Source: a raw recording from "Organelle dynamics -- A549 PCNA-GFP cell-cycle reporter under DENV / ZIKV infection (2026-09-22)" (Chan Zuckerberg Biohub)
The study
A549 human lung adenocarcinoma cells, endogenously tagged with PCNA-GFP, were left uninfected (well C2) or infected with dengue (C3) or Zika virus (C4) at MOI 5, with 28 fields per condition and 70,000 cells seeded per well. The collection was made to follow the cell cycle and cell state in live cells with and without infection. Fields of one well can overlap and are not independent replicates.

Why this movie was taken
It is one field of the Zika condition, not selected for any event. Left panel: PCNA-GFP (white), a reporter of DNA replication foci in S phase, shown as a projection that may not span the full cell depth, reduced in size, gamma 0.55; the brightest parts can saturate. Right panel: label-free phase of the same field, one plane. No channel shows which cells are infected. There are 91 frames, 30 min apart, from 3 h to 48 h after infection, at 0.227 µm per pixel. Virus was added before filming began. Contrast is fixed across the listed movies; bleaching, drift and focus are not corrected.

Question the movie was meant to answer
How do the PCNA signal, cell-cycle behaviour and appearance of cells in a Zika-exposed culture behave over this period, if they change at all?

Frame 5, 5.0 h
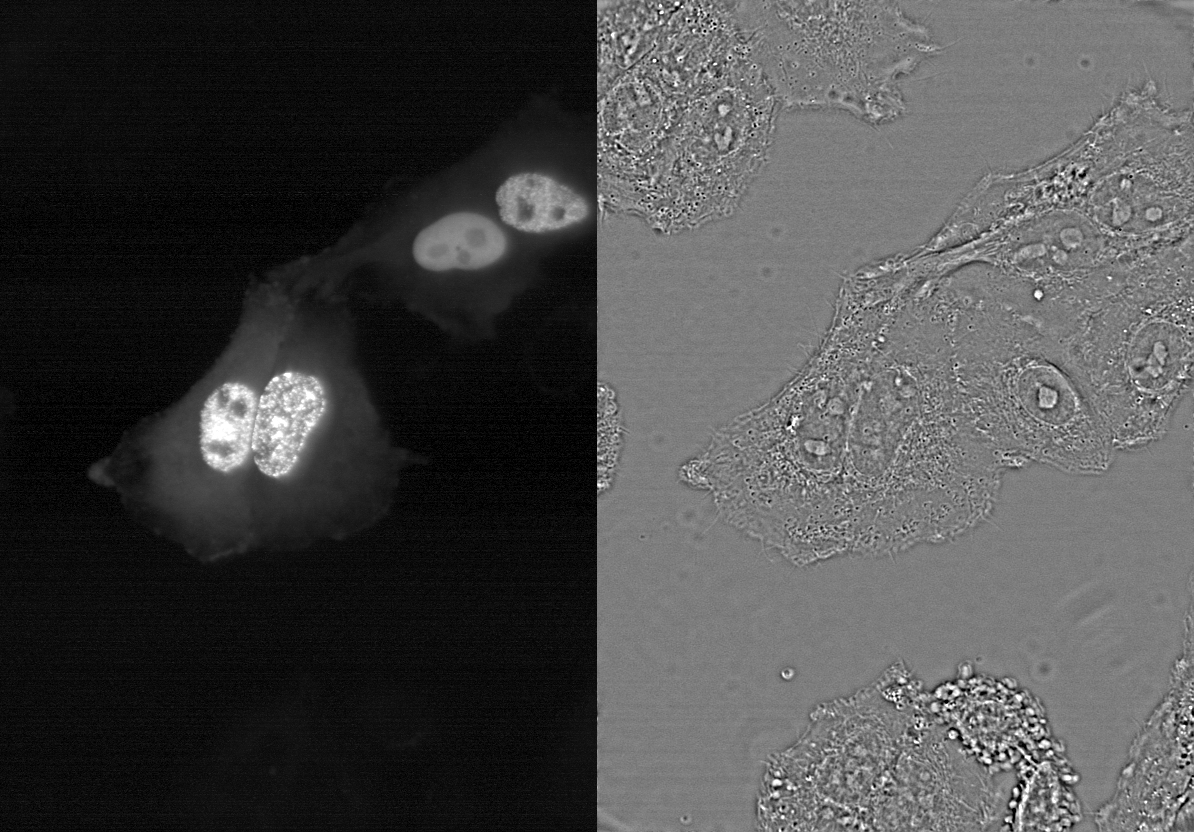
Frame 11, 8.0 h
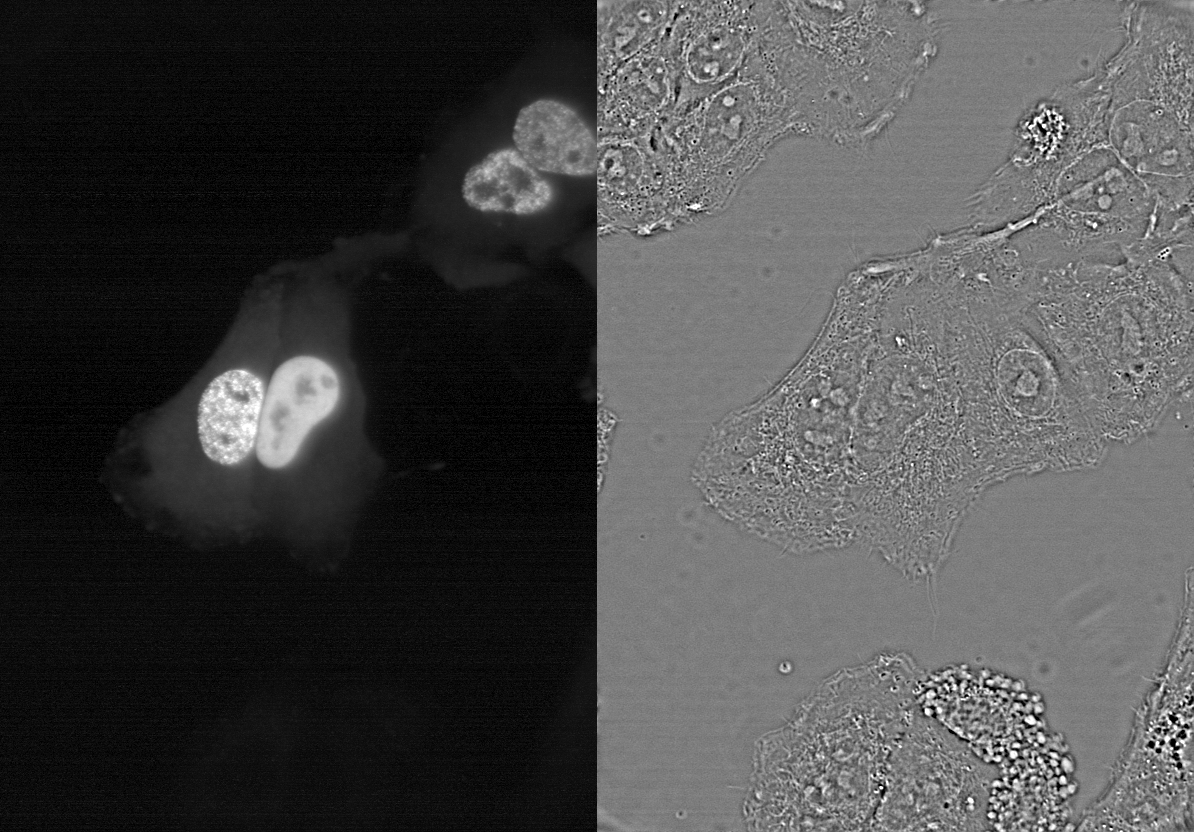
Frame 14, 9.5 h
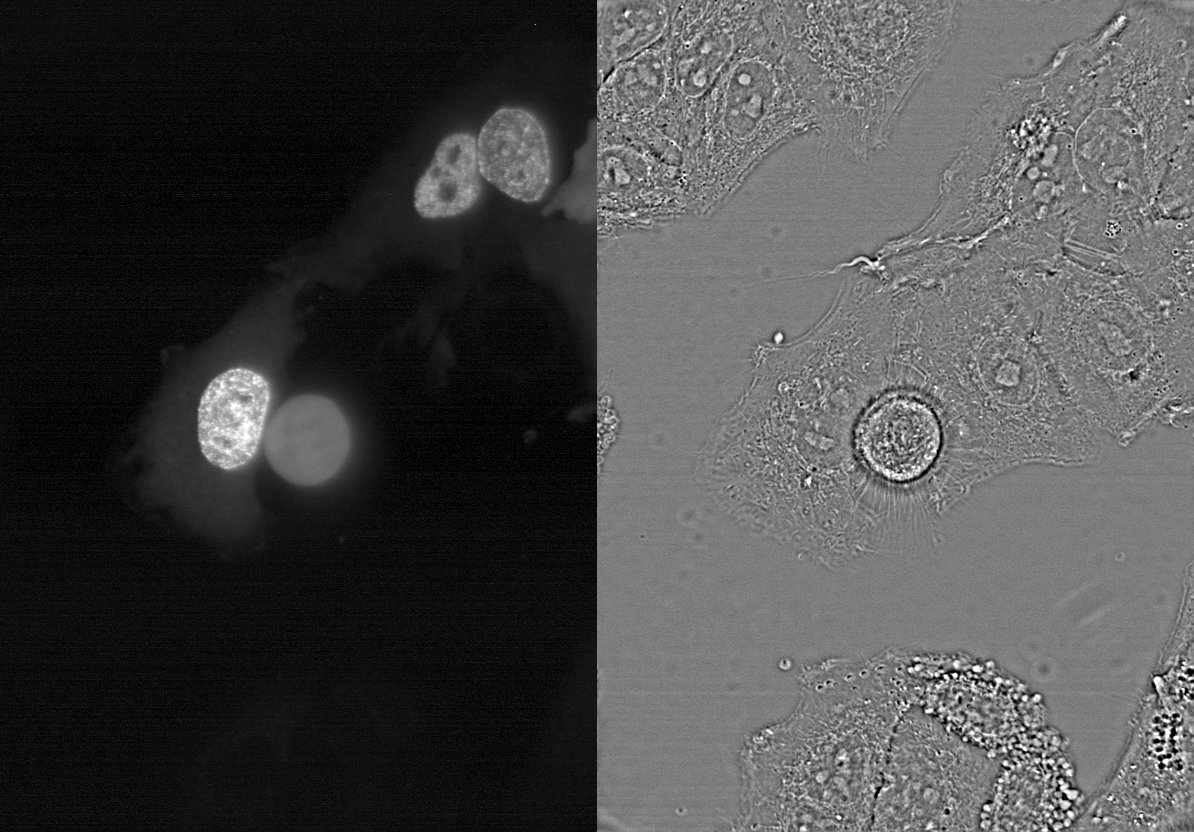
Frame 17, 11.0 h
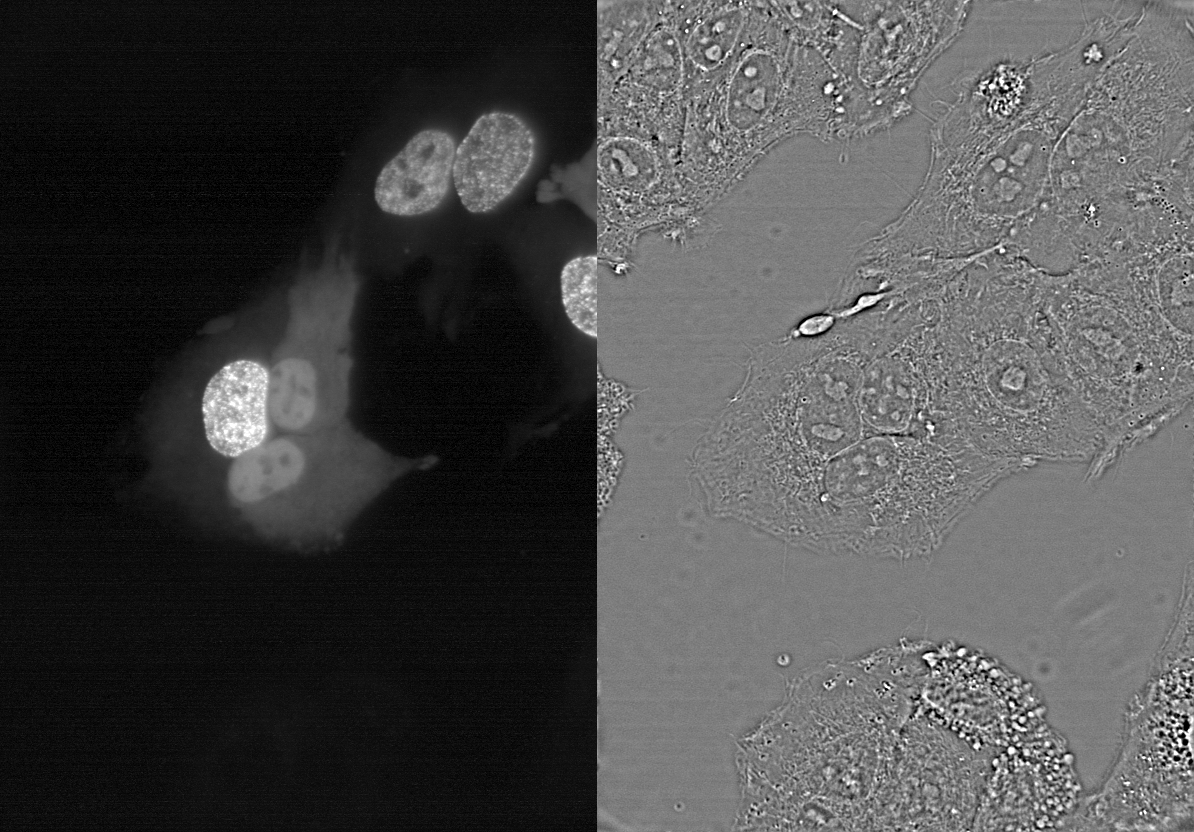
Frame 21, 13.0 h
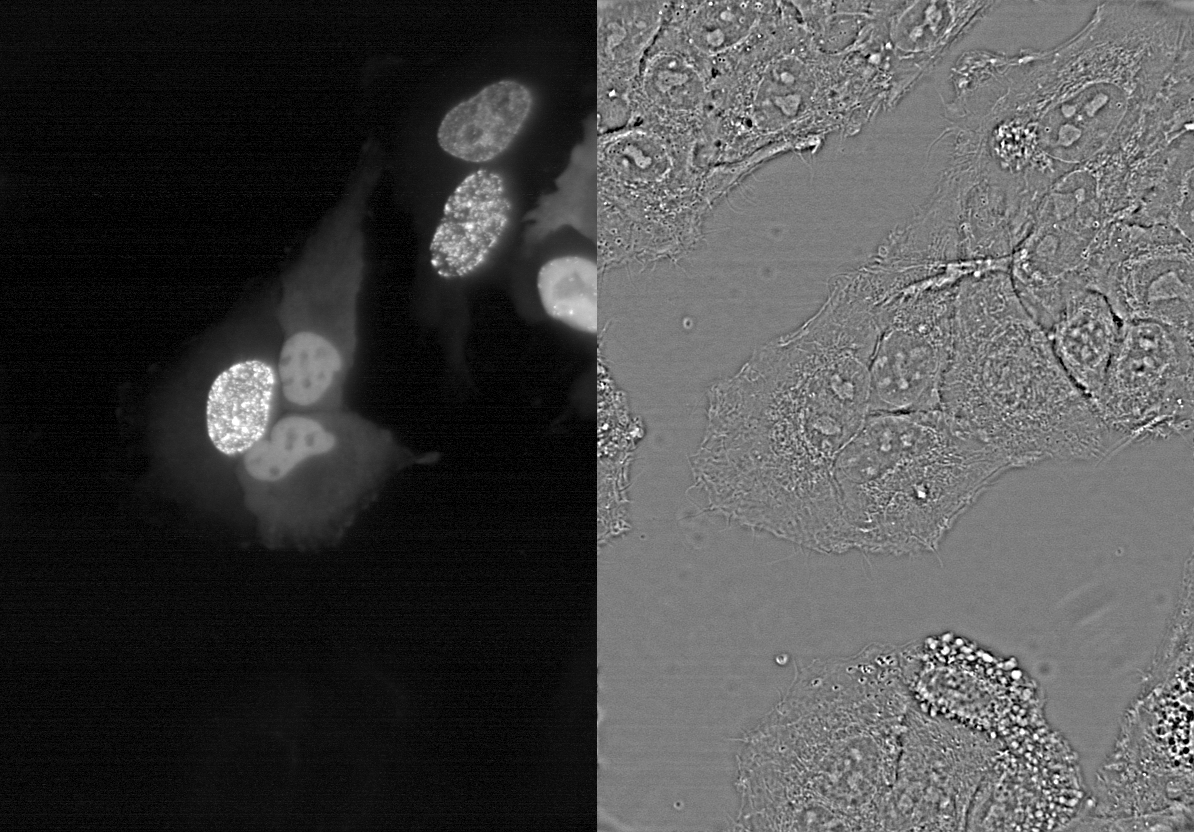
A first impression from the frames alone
A cell from the pair that blebbed for about 20 h apparently migrates and divides again, and one of its daughters also blebs for hours. Seen: after the division at about 4.5 h, the lower pair blebs until roughly 24 to 26 h, while other daughters settle within about an hour. From 28.5 h a spread cell from this spot sends a process to the upper island and bridges the gap. It retracts at 34 h and is two bodies at 34.5 h. One body flattens quickly. The other is elongated and bead-edged from 35 h to about 40 h and smoother by 41.5 h. Inference: long blebbing did not stop growth or division, with about 30 h between divisions, and a weak cortex or high contractility may pass through mitosis to one daughter more than the other. The notes record these as separate events and say both later bodies flatten. Cortical blebbing at mitotic exit is well known; persistence and recurrence within a lineage are the unusual part.

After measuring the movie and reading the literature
Long-blebbing cell divides again; uninfected cell does too
A cell that stayed covered in small surface bubbles for about 20 hours after its birth flattened, divided again 30 hours after its birth, and left one daughter bubbly for about 7 hours, but one uninfected cell of the same line went through a similar sequence, so the virus is not needed.

What is untested comes first: blebbing time was not scored for every division in any well, so neither inheritance nor an effect of infection on frequency can be judged, and no marker shows that the beads are actomyosin blebs.

When a cell divides, its surface commonly throws out small blebs before the daughters flatten. The first reader saw a pair that seemed to do this for about 20 h, then thought that one divided again and that one of its daughters also blebbed for hours. That sequence is real. The mother rounds at 4.0 h and two beaded daughters are present at 4.5 h. The upper one keeps its place and recognisable nucleus as the beads fade, stretches across the gap from about 28 h, rounds at 34.0 h and is two cells at 34.5 h. Bright spots around it number 21-37 from 5 to 22 h and 1-4 from 26.5 to 33.5 h; around the right granddaughter 14-21 from 36.5 to 41 h, with a dip to 8 at 36 h; around a flat neighbour 0-10. The left granddaughter looks flat within an hour or so, though its count touches 12 once more at 36.5 h.

Two facts were missed. The other sister also divides, rounding at 36.0 h, and its upper daughter is beaded for about 2 h. The mother already carried beads before she rounded. So 2 of 2 blebbing sisters completed a cycle, and long blebbing did not prevent division. That part of the interpretation is supported.

A viral cause is not needed, and an inherited weak cortex is not shown. In an uninfected well one cell divides at 14.5-15.0 h; one daughter settles in about 4 h, the other is beaded with interruptions to about 33.5 h, smooths, rounds at 41.5 h and has beaded daughters. Its mother was smooth, which speaks against inheritance. Other uninfected fields contain cells beaded for hours. In the main lineage 2 of 3 scored granddaughters settled quickly, and position is a rival, since the long-beaded one faced the gap. Against an exact match, the control episode was less continuous, and coarse viewing of two other infected movies found no long episode.

Phase is a single plane, so brief losses of beads may be focus, but neither focus nor projection makes the divisions.

No paper accompanies the record. The nearest opened paper, PMC10778383, reports spontaneous blebbing in 0-5% of HT1080 cells and blebbing during re-spreading. What remains new is descriptive: hours-long blebbing between two divisions in three A549 cells.

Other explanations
1. Heritable weak cortex or high contractility, passed unequally (first reader). Probability 0.12. The needed test, mother-daughter and sister correlation over many divisions, was not run. For: beaded progeny in both branches of the main lineage and in the control. Against: the control mother was smooth at frames 21-23 before producing the long-beaded daughter; the upper daughter was smooth for about 7 h before mitosis; 2 of 3 scored granddaughters settled within about 3 h.
2. Local setting: a free edge or poor adhesion prolongs spreading. Probability 0.35 as a contributor, not exclusive of the best explanation. For: the long-beaded granddaughter faces the gap, its smooth sister does not. Against: the control cell went on beading after its gap closed.
3. Zika as necessary cause of this kind of episode. Probability 0.03. Against: uninfected case, onset at 3.5-4.5 h. An effect on frequency or duration is untested.
4. Apoptosis. Under 0.01; the cell spreads and divides.
5. Tracking error. 0.02; nucleus and boundary are continuous.
6. Focus or single-plane artefact for the whole episode. 0.02; neighbours in the same frames are smooth. Against my reading: in C2_0126 two adjacent cells lose and regain beads together at frames 46-48, so short fluctuations may partly be focus or a shared disturbance.

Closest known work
Nearest opened: PMC10778383 (passages), HT1080 cells. Same: 0-5% of untreated cells bleb spontaneously while others do not; active blebbing in early cytokinesis and re-spreading; vimentin distribution linked to which edges bleb. Differs: other cell line, and in the passages read no lineage followed over two divisions and no hours-long episode after division. What is left as new: only a description of hours-long blebbing between two divisions in A549, in 3 cells.
PMC7018508 (opened at passages): cycle lengths are similar in sisters while ancestral correlations fade. Same: fits sisters re-dividing at 30 and 32 h. Differs: not about blebbing.
PMC6056535 (abstract opening only): abLIM1 cortex networks prevent tension-induced blebbing. A mechanism lead only.
PMC4632591 (abstract opening only): bleb retraction model; blebs have roles in mitosis and locomotion.
Recalled, not tested: early electron microscopy of blebs on CHO cells in G1; a check did not find it.

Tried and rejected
Whole-field bright-spot count per movie: uninformative. It rises with crowding and debris, and its clustering threshold missed the obvious beaded pair, so it is not used as evidence for absence. PCNA staging of the beaded cells: signal too faint. First attribution of the long-beaded C2_0126 cell to the frame 26-27 division: corrected to the frame 24-25 division. An earlier draft said three of four granddaughters settled; only three were scored, and two settled. Not run: mother-daughter correlation, per-division blebbing times, spot count on the control lineage.

